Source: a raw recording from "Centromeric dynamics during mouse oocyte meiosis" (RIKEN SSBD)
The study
The collection holds confocal time-lapses of mouse oocytes in meiosis, on SUMO, PIAS ligases (enzymes that attach SUMO to proteins), Sgo2 and PP2A at centromeres, and on centromeric cohesion.

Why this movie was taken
It is one of several recordings of oocytes expressing mNeonGreen-PIAS1(dn), the dominant-negative C350S form of this SUMO ligase; other recordings in the collection show oocytes expressing mNeonGreen-CENP-C instead. Left panel: fluorescence, with the PIAS1(dn) fusion in green and H2B-mCherry (chromosomes) in magenta, as a maximum projection of 10 planes 2.7 µm apart, so depth is lost. Right panel: transmitted light, middle plane only. Each field is 30 µm wide (0.068 µm per pixel), so only part of the oocyte may be in view. There are 59 frames about 15 min apart, from 0 to 872.7 min; one is missing and black. The stage at the first frame is not recorded, and no treatment time is given. Jumps of the whole field are probably the microscope re-centring on the chromosomes. Images are smoothed, gamma 0.8, with one fixed contrast per channel for this movie alone, so a weak channel can show mostly background. Bleaching is uncorrected.

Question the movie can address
In an oocyte expressing PIAS1(dn), where is the fusion protein over time, and how do the chromosomes behave?

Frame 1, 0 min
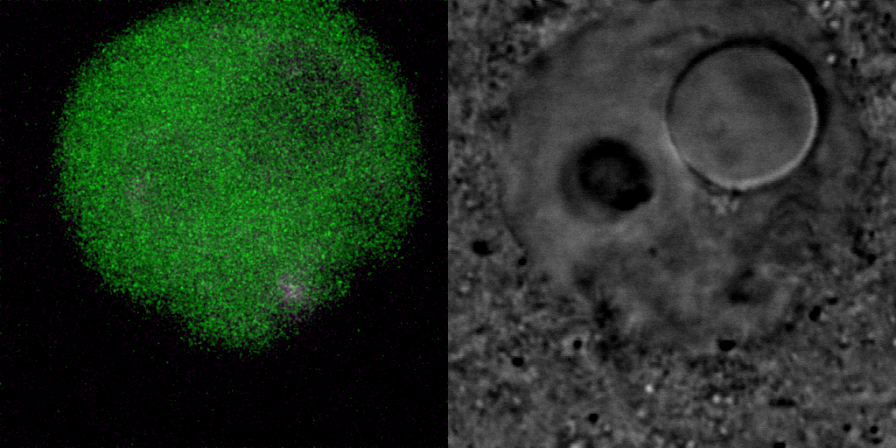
This mouse oocyte is still in prophase I arrest, with its germinal vesicle (the large nucleus) intact. Transmitted light shows a smooth nucleus, roughly 24 µm across, set in granular cytoplasm. It contains a rounded body about 10 µm wide, the nucleolus, and a smaller dark body that may be a second one.

The PIAS1(dn) fusion fills this nucleus and is nearly absent from the cytoplasm, so the protein is imported and retained behind a working nuclear envelope. Its dimmer signal over the large nucleolus suggests partial exclusion, blurred by projection through depth. No centromere-like spots stand out from the nucleoplasmic pool. H2B-mCherry is faint, with a small patch at the nuclear edge and weaker traces elsewhere; probably these are clumps of still-decondensed chromatin, but individual bivalents cannot be resolved.

In normal oocytes, CDK1 activation breaks down the envelope, chromosomes condense, and a spindle aligns the bivalents. Separase then cleaves arm cohesin so homologs part at anaphase I, while Sgo2–PP2A protects centromeric cohesin until meiosis II. PIAS ligases promote SUMO attachment; C350S, in the catalytic RING region, should compete with the endogenous enzyme. The movie can test where this mutant goes once the nucleus opens and whether chromosomes still condense, align and segregate.

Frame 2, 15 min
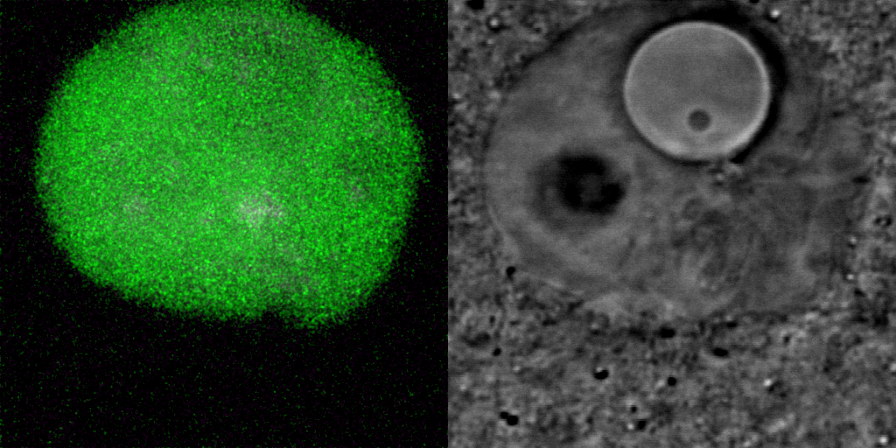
The oocyte remains in prophase I arrest: PIAS1(dn) is still confined behind a sharp nuclear boundary, so the envelope is still holding the protein in. The nuclear pool is brighter than 15 min ago. If the fusion is being made from injected mRNA, as is usual in such experiments, ongoing translation and import could explain this, but a shift of the nucleus within the imaged depth could too. The fusion still forms no centromere-like foci.

The germinal vesicle has become broader and less round, with a shallow dent in its lower margin. Cytoplasmic forces may be deforming the envelope, or the nucleus may have rotated; a dent alone does not show that breakdown has begun. The nucleolus has shifted, and a small dark inclusion, possibly a vacuole, is now in focus inside it. The H2B patch now projects inside the nuclear outline, more diffuse than before, which fits chromatin moving with the nucleus rather than condensing into bivalents.

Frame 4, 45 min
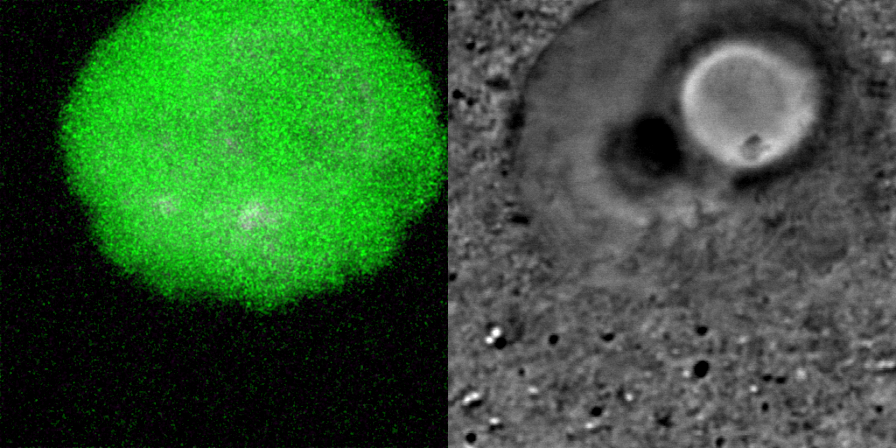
The oocyte still holds its germinal vesicle closed: PIAS1(dn) stays concentrated in the nucleus, with almost none in the cytoplasm, so the envelope has not yet become freely permeable. The nuclear pool has brightened at each time point, which favours continued synthesis and import of the fusion over a one-off shift in depth, though depth could still contribute. The fusion has formed no centromere-like foci.

The lower nuclear margin, which had a single dent, is now scalloped in several places. Cytoskeletal forces or a softening lamina could produce this, and it may precede breakdown, but the nucleolus persists and the fusion has not leaked out. The blurred nucleolar rim and partly lost nuclear outline in transmitted light probably reflect the nucleus leaving the focal plane, so they do not show dissolution.

H2B now marks two somewhat tighter clumps, the larger near grainy material beside the nucleolus. This may be early chromatin compaction or clumps turned into clearer view; bivalents remain unresolved.

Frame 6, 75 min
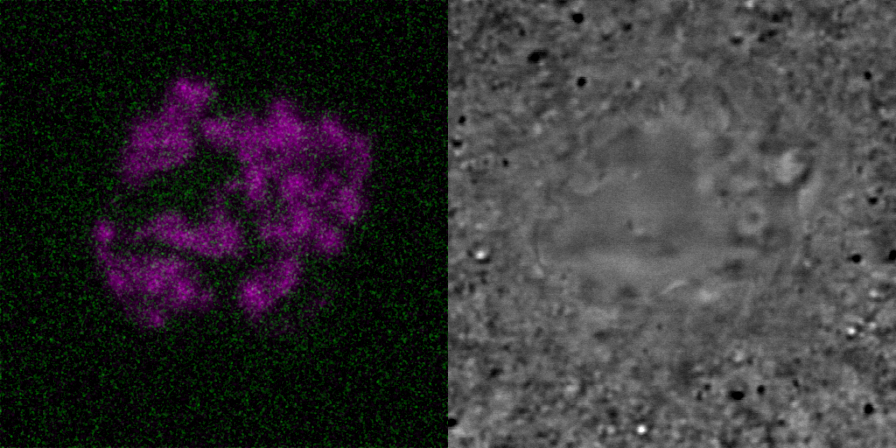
The oocyte has resumed meiosis: its germinal vesicle broke down between 45 and 75 min. The PIAS1(dn) fusion has lost its nuclear boundary and spread through the cell: its signal falls roughly twenty-fold from the nuclear level, while the surrounding cytoplasm becomes at least three times brighter than it was before breakdown. Transmitted light shows no large nucleolus, only a smooth, ill-defined, granule-poor zone. In mouse oocytes, CDK1 activity drives this breakdown. Spilling a 24 µm nucleus into an oocyte of typical width, roughly 75 µm, would dilute the fusion about thirty-fold, so its dimming does not require degradation. The scalloped envelope at 45 min was therefore probably a late prelude to breakdown.

H2B now marks many compacted clumps spread over about 18 µm, too crowded in projection to count as bivalents. Condensation concentrates the histone, though re-centring on the chromosomes probably adds signal. The oocyte thus appears to be in early prometaphase I, with no alignment yet. PIAS1(dn) does not stop envelope breakdown or visible compaction here, and shows no clear chromosomal or centromeric enrichment; a weak bound pool could be hidden in noise.

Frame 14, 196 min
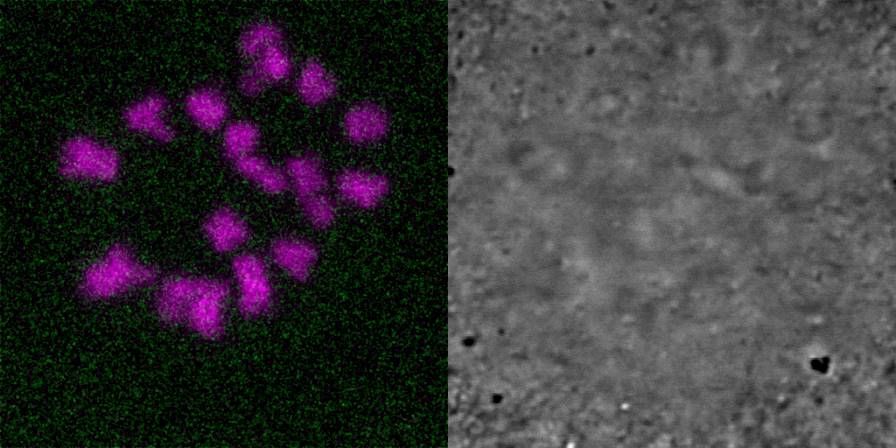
The oocyte has finished most of its visible chromosome compaction and is in prometaphase I without alignment. The crowded H2B clumps begin separating by 90 min, and by 120–150 min they are compact, mostly separate bodies. About 15–18 can now be distinguished, near the mouse's 20 bivalents given overlap, so most are probably single bivalents with homologs still joined. Condensin and topoisomerase II normally drive this resolution, and PIAS1(dn) has not prevented it here.

The chromosomes shift between frames but have spread to about 22 µm rather than gathering. At little more than two hours after breakdown this is not late, because congression in meiosis I takes about four hours in mouse oocytes (PMC6680117). The loose, partly ring-like scatter probably surrounds a spindle still being built, but microtubules are unlabelled.

A wrinkled border around the smooth zone at 90–135 min shows that envelope remnants probably outlasted the permeability barrier, so the 75-min breakdown was incomplete structurally. PIAS1(dn) remains as a faint signal spread through the cell, without centromeric foci.

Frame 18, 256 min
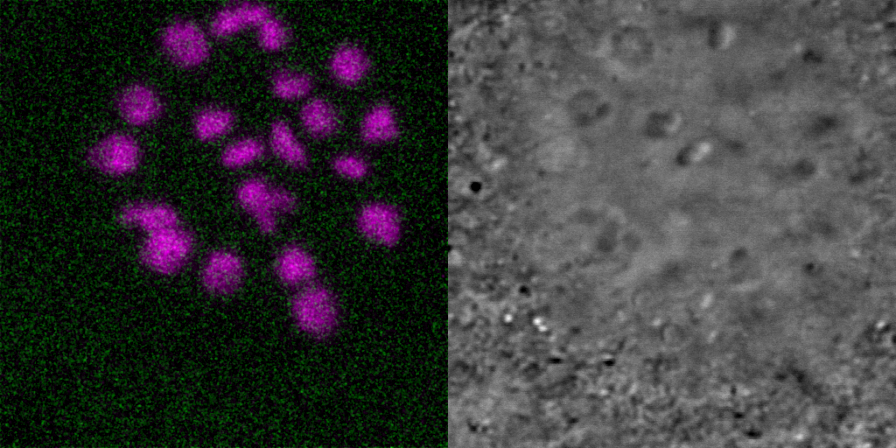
The oocyte remains in meiosis I with its homologs apparently still joined. Its bivalents first spread further, to at least 24 µm across at 211–241 min, and have begun to draw back to about 22 µm by 256 min. Roughly 19–20 H2B bodies can then be told apart, matching the mouse's 20 bivalents; wholesale homolog separation should give about 40. Many have changed from V-shaped or elongated to compact, rounded profiles, through further condensation, rotation or both.

The set has an outer ring and several bivalents inside. At least six bodies now have counterparts in the single transmitted-light plane, where few were visible at 196 min. The bivalents may therefore be gathering into a belt or plate viewed along the spindle axis, which would also explain the rounded profiles, though refocusing could contribute. I would soften the earlier "without alignment": this projection cannot separate scatter from an end-on plate. The granule-poor area around them fits an organelle-excluding spindle region, but no microtubules are labelled.

The diffuse PIAS1(dn) signal has crept up by about a third since 75 min, suggesting that new fusion is still being made. It shows no enrichment on chromosomes or centromeres.

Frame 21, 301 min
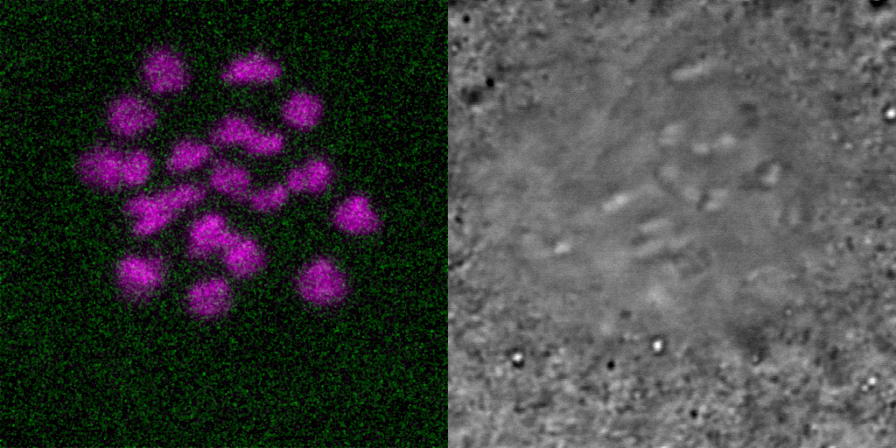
The oocyte remains in meiosis I, and its bivalents draw modestly closer without forming an evident plate. The set shortens along one dimension from about 22 to 18 µm but stays about 20 µm wide; most of this change has occurred by 271 min. Around 18–20 H2B bodies remain distinguishable through overlaps, so there is still no sign of wholesale homolog separation.

Peripheral bivalents mostly keep their rounded profiles and order around the set, while inner ones turn, elongate and change neighbours. In transmitted light, more bodies now lie in the middle plane, several roughly parallel. Kinetochore attachments may be starting to orient bivalents along a shared axis, but without labelled spindle or kinetochores, tension cannot be inferred. These mixed orientations weaken the earlier suggestion of a plate seen end-on; bivalents distributed around a microtubule ball or an immature spindle fit at least as well.

PIAS1(dn) still shows no detectable chromosomal or centromeric enrichment.

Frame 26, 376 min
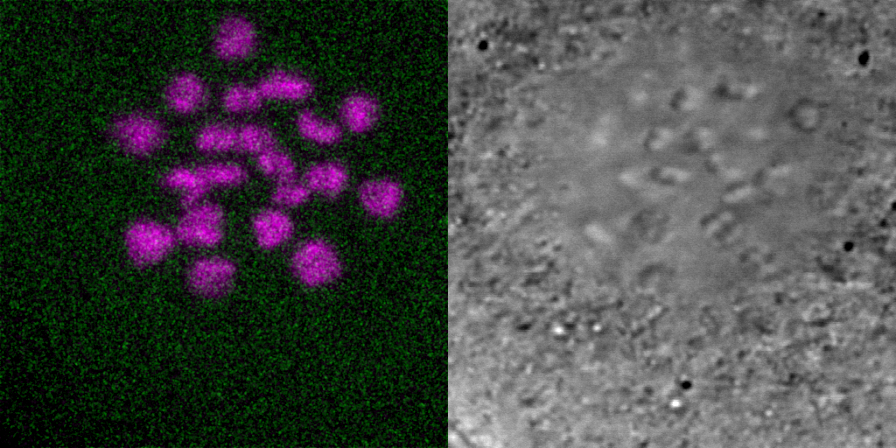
The oocyte remains in meiosis I with its homologs still joined. About 20 H2B bodies can now be told apart, the mouse bivalent number. Roughly five hours after envelope breakdown this is not late, since normal mouse oocytes usually enter anaphase I several hours later.

The bivalents show no net gathering: the set still spans about 19–20 µm. The outer, rounded ones keep their order, while the inner, more elongated ones rotate and change neighbours, crowding together by 346 min and spreading again by 376 min. The outer bivalents thus seem more constrained, probably by spindle attachments or surrounding cytoplasm, while inner ones are still reorienting.

More than ten bivalents, central and peripheral, now match bodies in the single transmitted-light plane. This shared depth revives the possibility of a broad plate viewed near the spindle axis, which I had weakened at 301 min, but the inner orientations suggest incomplete biorientation. Spindle labelling would be needed to decide.

PIAS1(dn) remains without detectable chromosomal or centromeric enrichment.

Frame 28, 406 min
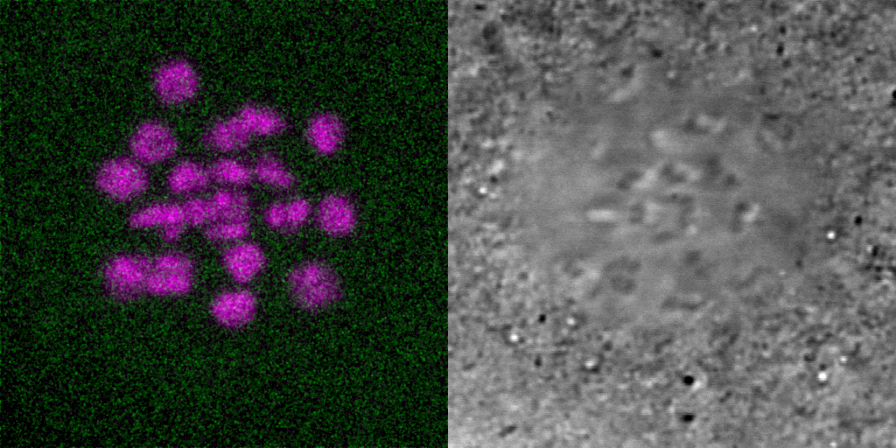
The oocyte remains in meiosis I with its homologs still joined. About 19–20 H2B bodies can be distinguished, allowing for overlap near the centre, so there is no sign of the doubling that homolog separation would bring.

The bivalents draw slightly closer, mainly along one dimension: the set narrows from about 20 to 17 µm by 391 min and then holds, while its other dimension stays near 18–19 µm. Rotation of the whole set could contribute. The outer bivalents keep their order and rounded profiles. The inner ones regroup from a bent chain into rough rows, with several long axes now nearly parallel and one bivalent clearly two-lobed. This could reflect kinetochore pulling that orients them along a common axis, but it would not fit a plate viewed strictly end-on. A tilted plate or an immature spindle remains possible.

PIAS1(dn) still shows no detectable enrichment on chromosomes or centromeres.

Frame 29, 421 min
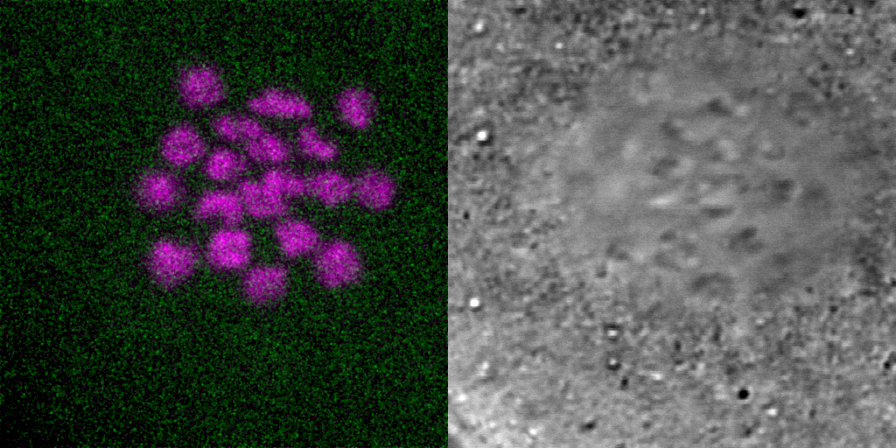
The oocyte remains in meiosis I with its homologs apparently still joined: about 19–20 H2B bodies can be told apart, allowing for overlap near the centre.

The bivalents draw slightly closer along one dimension, from about 18 to 16 µm, and stay about 18 µm across the other. The outer ones keep their order but turn together by roughly 6°, as if held in one connected structure, probably the spindle. The two bivalents touching at the edge at 406 min have separated. The inner ones lose the rough rows and now mix rounded and elongated profiles, so the parallel orientation noted at 406 min was not stable; they are probably still reorienting, and stable biorientation is not evident.

The probable oocyte edge, already near this corner of the field, shows more clearly, and the diffuse green-channel signal drops toward zero beyond it. That signal is therefore cytoplasmic. It has about doubled since 75 min, which steady autofluorescence would not explain, so it is probably PIAS1(dn) still being made from injected mRNA. The fusion still shows no enrichment on chromosomes or centromeres.

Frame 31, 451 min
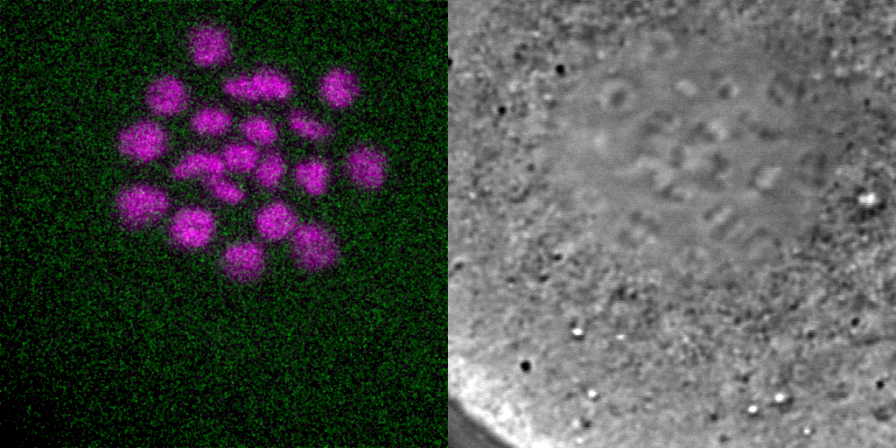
The oocyte remains in meiosis I with its homologs still joined. The inner bivalents have moved apart enough to count 20 H2B bodies, the number of intact mouse bivalents.

The modest narrowing at 406–421 min was not lasting: the set now spans about 18 by 18 µm, so I would not read it as progressive congression. The tight central cluster loosens by 436 min, and these bivalents change profile and spacing again by 451 min. The outer ones keep their order and swing together by about 17° up to 436 min, then back by about 7°. This rocking as one body supports a shared connection, probably the spindle. More bivalents now appear in the transmitted-light plane, some ring-like or two-lobed. This fits a broad plate seen partly end-on, with central bivalents still reorienting, but spindle labelling is needed to confirm it.

The oocyte edge is clearer, but the bivalents shift with it in the field, so this does not show spindle migration. PIAS1(dn) remains diffuse in the cytoplasm, with no detectable enrichment on chromosomes or centromeres.

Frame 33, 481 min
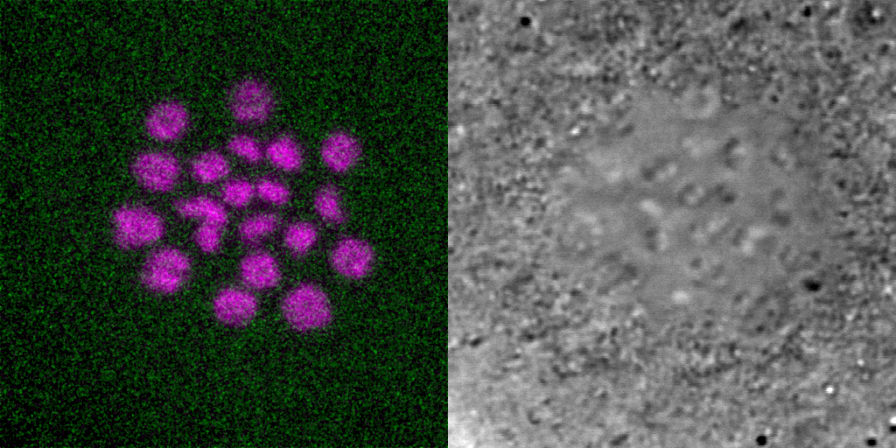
The oocyte remains in meiosis I with its homologs joined: 20 H2B bodies can be told apart, still matching the number of intact bivalents. About seven hours after envelope breakdown, this is still within the usual time before anaphase I, so it does not by itself indicate arrest.

Most outer bivalents turn the same way, by roughly 17° up to 466 min, then swing back by about 5° by 481 min, though by unequal amounts. They are probably carried by a shared spindle that rocks in the cytoplasm, while each retains some freedom to move. Also by 466 min, two touching pairs have come apart and one elongated inner bivalent has shifted toward the rim. The neighbour pattern is then largely kept to 481 min, so the inner bivalents may be reorienting less, though one quiet interval cannot establish stable biorientation.

The set still spans about 17–18 µm each way within a granule-poor zone, so no further congression is evident. PIAS1(dn) shows no chromosomal or centromeric enrichment.

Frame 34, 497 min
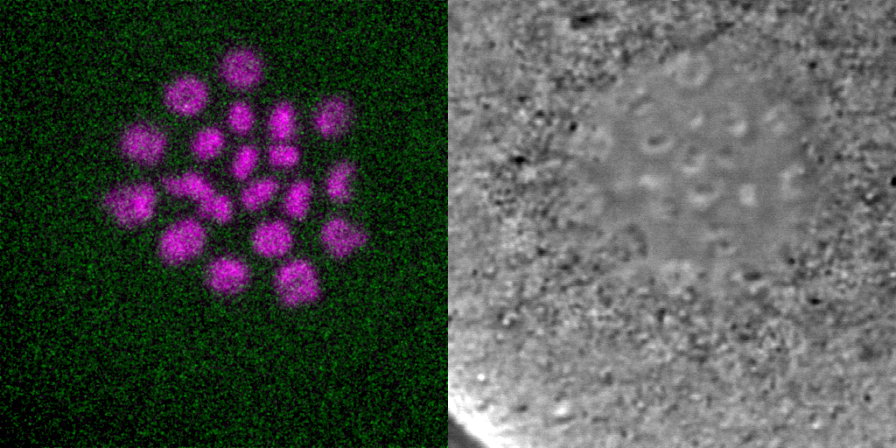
The oocyte remains in meiosis I with its homologs joined: 20 H2B bodies can still be followed, each with a plausible match at 481 min. Nearly all bivalents keep their neighbours for a second interval, and the set still spans about 17–18 µm, so it is neither congressing nor scattering. The earlier shared turning is not evident here; after allowing for the common shift, which the oocyte edge shares, most bivalents move only about 1 µm or less.

Several inner bivalents nevertheless change shape in place. Two that looked rounded are now elongated, others tilt differently, and the bent pair straightens. I would therefore refine the 481-min suggestion: positions are settling, but orientations are not. This fits bivalents held in a spindle while kinetochore attachments are still being adjusted, though tilting through depth would look similar. Stable biorientation is not shown.

PIAS1(dn) remains without chromosomal or centromeric enrichment.

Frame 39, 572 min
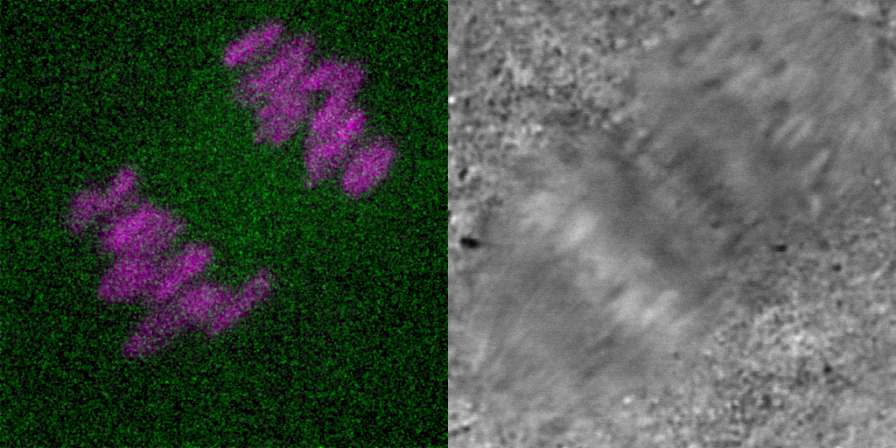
The oocyte has entered anaphase I: between 557 and 572 min its single chromosome mass split into two groups about 15 µm apart, roughly 8.5 hours after envelope breakdown, within the normal mouse range. This implies that APC/C became active and separase cut arm cohesin, so PIAS1(dn) did not block homolog separation here. No lagging chromosome or bridge is evident, but crowding prevents checking for 20 chromosomes per group.

From 512 to 542 min the bivalents turned from a disc-like view into a band about 17 µm long, and transmitted light revealed parallel fibres, probably spindle microtubule bundles, running across it toward the oocyte edge. The spindle probably rotated, though whole-oocyte rolling remains possible. The similar diameter shows that the earlier scatter was largely a broad plate seen end-on, so my doubts about congression and biorientation were too strong.

PIAS1(dn) is still not enriched on chromosomes. Between the separating groups, however, its signal is about 1.6 times that in the surrounding cytoplasm, and no such excess was there at 557 min. Fusion gathering in the central spindle could explain this; so could a change in local thickness or depth as the cell begins to divide.

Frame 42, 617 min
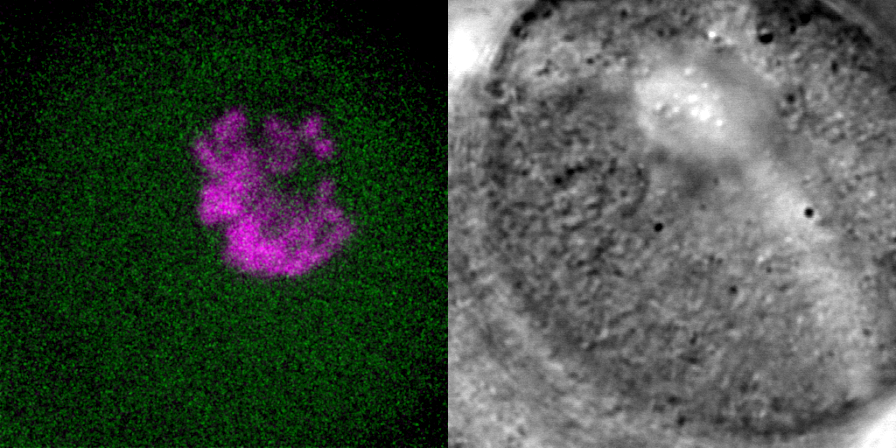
The oocyte has completed the first division as well as homolog separation. By 587 min its chromosome groups are at least 20 µm apart, up from 15 µm, and a curved membrane border with a cell-free notch at its edge lies between them. In normal oocytes an actomyosin ring cuts off the first polar body here, so PIAS1(dn) does not visibly block polar-body extrusion, although abscission cannot be judged.

From 602 min the field follows one group, and the other fades at its edge, probably leaving the imaged depth. The followed compartment is only about 30 µm across, so it is probably the polar body; its later behaviour may not represent the oocyte.

These chromosomes first appear as roughly 20 crowded bodies, plausibly dyads, then merge by 617 min into an irregular open ring about 11 µm wide. In other mouse oocytes chromosomes cluster most tightly and partly decondense about 40 min after anaphase I begins, in interkinesis (PMC6680117). The timing fits here, though a changed view could contribute.

The fusion's haze fills both compartments but not the notch, so it is a cellular signal. The midzone excess has not resolved into a midbody focus, and no chromosomal enrichment appears.

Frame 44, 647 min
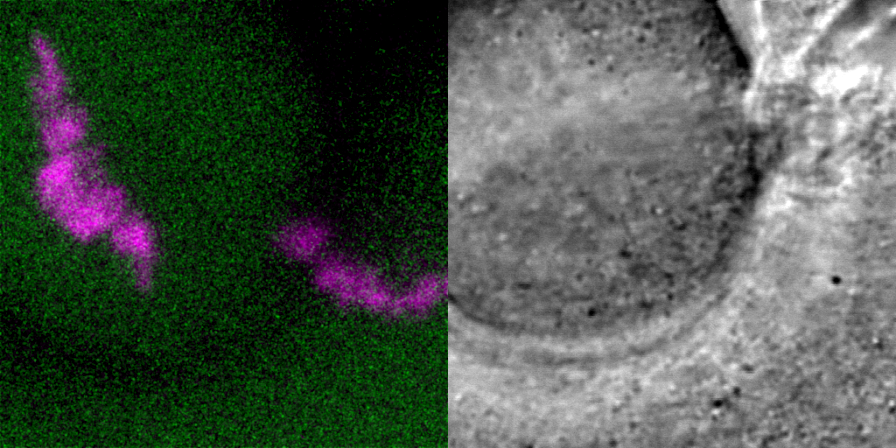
The oocyte holds two separate chromosome sets in two cell bodies, so the first division has persisted. The set that faded after 602 min, or at least a second set, is back in view at 647 min, which fits its having left the imaged depth rather than dispersed. One set lies in a rounded body whose edge fits a diameter of roughly 28 µm, large for a first polar body but probably that. The other lies just across the border, near the oocyte cortex, where chromosomes normally stay to build the meiosis II spindle.

The open ring barely changes by 632 min. By 647 min the set in the rounded body is a lumpy, tapering band about 19 µm long, while its partner is a curved band running out of view. Rolling could expose such profiles, though stretching is possible; neither is clearly a metaphase II plate.

PIAS1(dn), concentrated in the original nucleus, fills both cells diffusely without gathering around chromatin. This argues against re-formed nuclei that could import it. It does not exclude partial decondensation, because interkinesis normally softens the chromosomes briefly, for about 40 min in other mouse oocytes (PMC6680117), and the merged outlines here fit that stage.

